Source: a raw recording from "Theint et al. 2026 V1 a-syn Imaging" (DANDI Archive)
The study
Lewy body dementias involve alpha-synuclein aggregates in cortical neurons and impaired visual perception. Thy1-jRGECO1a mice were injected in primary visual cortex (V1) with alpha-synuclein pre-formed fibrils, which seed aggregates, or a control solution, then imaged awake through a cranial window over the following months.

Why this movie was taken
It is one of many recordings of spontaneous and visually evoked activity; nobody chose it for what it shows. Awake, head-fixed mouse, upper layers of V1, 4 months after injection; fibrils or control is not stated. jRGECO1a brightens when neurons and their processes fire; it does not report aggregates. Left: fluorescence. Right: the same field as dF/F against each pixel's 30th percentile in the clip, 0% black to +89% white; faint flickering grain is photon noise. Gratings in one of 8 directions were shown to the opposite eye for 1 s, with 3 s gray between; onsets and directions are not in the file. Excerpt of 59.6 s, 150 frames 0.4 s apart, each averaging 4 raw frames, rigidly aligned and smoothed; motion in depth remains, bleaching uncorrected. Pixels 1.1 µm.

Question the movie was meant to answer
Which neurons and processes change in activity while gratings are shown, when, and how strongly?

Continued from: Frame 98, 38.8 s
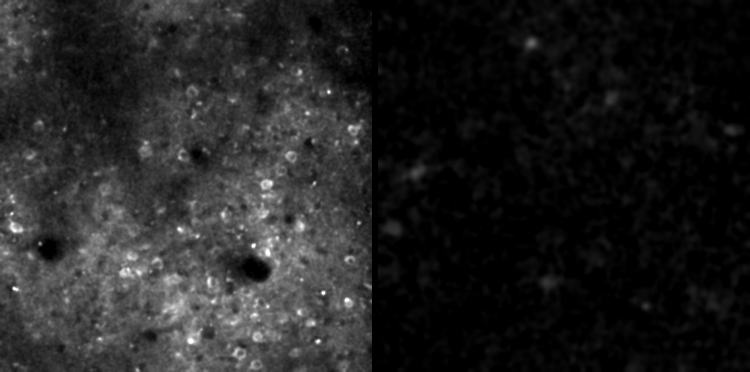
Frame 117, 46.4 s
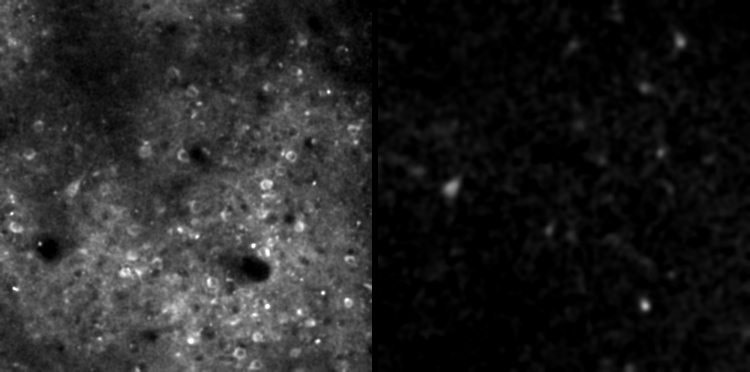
Layer 2/3 alternates dark stretches with brief events, then recruits one neuron strongly. At 40.0 s a soma at the field's margin keeps a weak signal while the rest darkens. At 40.4-40.8 s a few somata and a diffuse patch of neuropil between them rise weakly to moderately. At 42.8 s three well separated neurons rise within one frame: a cell in the upper tissue to about 70% of the dF/F scale, the repeat burster to 60%, and one in the shade to 40%. The first two fall below a third at 43.2 s, as a few spikes would give. At least one grating must begin between 40.0 and 44.0 s, so either event could be a response, or neither.

At 45.2 s three somata near the shade's edge are faintly raised, and a cell near the large vessel reaches about 60% at 45.6 s and is gone by 46.0 s. By 46.4 s the repeat burster climbs from baseline to nearly 60%, its teardrop body tapering into a likely proximal dendrite, so it probably fired a short burst.

A faint neuropil lift accompanies this. A small spot jumps to about 70% at 40.4 s and again at 46.4 s, with weaker events between; after 40.4 s it declines over about a second, so it is probably an active neurite rather than a punctum shifting in focus.

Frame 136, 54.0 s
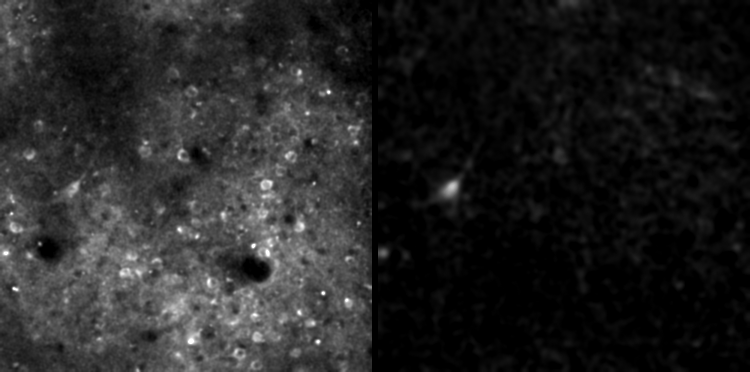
Two neurons enter the most prolonged strong activity so far, partly in step, while the rest of layer 2/3 stays mostly quiet. The repeat burster at the shade's edge fades to a quarter of the dF/F scale at 47.2 s, saturates at 47.6 s, stays at or near the top until 50.4 s and is still above half at 50.8-52.0 s. Calcium from one brief burst would clear within about a second, so it probably burst repeatedly. Thin processes light at both poles of its spindle-shaped soma, probably dendrites invaded by back-propagating spikes.

The neuron beside the central vessel, about 125 µm away, rises with it three times: at 47.6 s, from 48.8 to 50.4 s, and at 52.0 s. Between these it falls to about a sixth of the scale, at 48.4 and 51.2 s, so it fired separate bursts. Shared input or arousal could couple the pair. The resting cells shift slightly at several of these steps, so the mouse may have moved, but a small shift cannot create signals this large in two cells.

Activity this long outlasts a 1 s grating, so a simple stimulus response is unlikely to explain all of it. The burster nearly disappears at 52.8 s, when the field is dark, and is silent at 53.6 s while its partner rises once more to nearly half. At 54.0 s the roles reverse: the burster returns strongly with a process lit and the partner fades. The pairing is therefore loose, and fresh spiking is likelier than refocusing.

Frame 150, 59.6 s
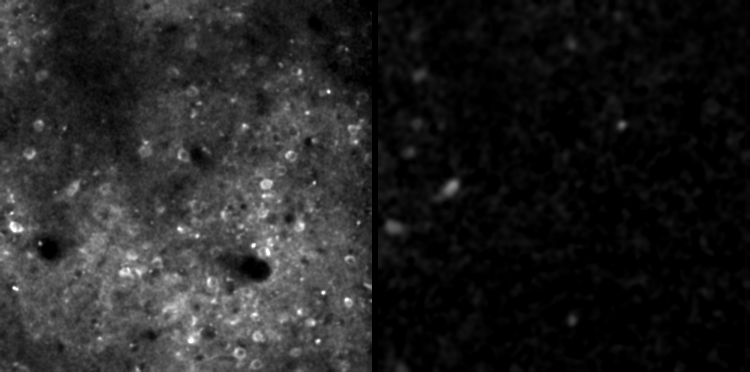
The neuron at the shade's edge, the repeat burster, fires two more strong bursts separated by near quiet. It saturates from 54.4 to 55.2 s with a long process lit, is down to a quarter of the dF/F scale by 56.0 s and lost by 56.8 s. A weak signal returns at 57.2-57.6 s and grows to nearly half the scale before the cell saturates again at 58.8 s with processes at several poles. The neuropil barely lifts then, so spikes invading the dendrites are likelier than refocusing. At 59.2 s the soma has dropped to about half the scale and its long process has gone, which fits faster dendritic clearance but is also expected of a faint signal. The soma then holds that level to 59.6 s, so it probably still fires a little.

Other neurons join in turn. The ringed cell that burst at 3.6 s fires again at 54.8-55.2 s, near the top of the scale. A cell at the margin is strong at 55.6-56.0 s, one in the upper tissue nearly saturates at 56.4 s for a single frame, and a shaded soma reaches about 70% at 57.6 s. A marginal cell rises moderately at 59.6 s.

The burster's two events begin nearly 5 s apart, and its earlier bursts keep no steady 4 s phase, so grating drive is possible for this cell but unsupported without stimulus times.

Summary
Layer 2/3 neurons of this awake visual cortex fired sparsely and mostly in turn. Spikes let calcium in through voltage-gated channels, jRGECO1a brightens, and clearance dims it again: after a typical event about a third of the signal was left 0.4 s later. From near rest at 0 s, single cells burst at 3.6, 4.0-4.4, 5.6-6.4 and 6.4-7.2 s, then mostly weak events followed. A neuron at the shade's edge fired a long burst at 14.0-16.4 s and returned at 18.0-18.8, 27.6, 34.0 and 42.8 s. Others burst at 19.6 and 22.8-23.6 s, two distant neurons burst together at 30.8 s, and several fired in sequence at 35.6-36.4 s. The shade-edge neuron then dominated, strong at 47.6-50.4, 54.0-55.2 and 58.8 s, joined by a neuron beside the central vessel until 52.0 s. Thin processes, probably dendrites invaded by back-propagating spikes, lit with several bursts. Neuropil rose only faintly and briefly, mostly without a visible shift of the resting cells, so much of this is probably real input.

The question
Partly. The movie shows which neurons and processes changed, when, and roughly how strongly: most somata stayed near baseline, moderate responders reached about a third to a half of the display scale (9.6, 23.6 s), and the strongest reached its 89% dF/F limit, so their true peaks are hidden (14.4, 30.8, 48.8, 58.8 s). Processes near 4.0, 14.4, 26.4, 30.8 and 54.4 s brightened more weakly. It does not show which changes gratings caused, because onsets and directions are missing. The neuropil has a weak tendency to rise about every 4 s (20.0, 23.6, 27.6, then 35.6, 47.6, 51.2 s), which chance would match about 3 times in 100. It is unmistakable in two other mice of the dataset viewing gratings, not seen in one more, and absent in this mouse before a black screen. Lifts at 9.6 and 25.2 s break it here. The shade-edge neuron shows no reliable 4 s rhythm. Nothing here tests an effect of fibrils.

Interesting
1. One neuron at the shade's edge burst repeatedly from 14 s and dominated the last 13 s while most neighbours stayed quiet. It could be tuned to some of the gratings, arousal-driven or unusually excitable. I am confident of the activity and that it is one cell, since position and dendrites match, but not of the cause. Aligning it to stimulus and running records, tracking the cell across sessions, then comparing treatment groups and staining for phosphorylated synuclein afterwards would test this.

2. That neuron and one about 125 µm away rose together at 47.6, 48.8-50.4 and 52.0 s, more in step than any time-shifted comparison of their signals, although little before 46 s. They may share input, tuning or an arousal state; slight tissue shifts at these times suggest the mouse may have moved. The calcium rises are quite certain, the link is not. Many trials with motion and arousal regressed out would show whether it is real.

3. Processes often faded before their somata (4.8, 7.2, 59.2 s). Thin dendrites may clear calcium faster because they have more membrane per volume. Confidence is low: somata sat at the display limit in most cases, and where one could be compared, at 4.8 s, the process kept about a third of its rise and the soma half. Faster volumetric imaging with a calcium-insensitive second label would separate clearance from saturation and focus.

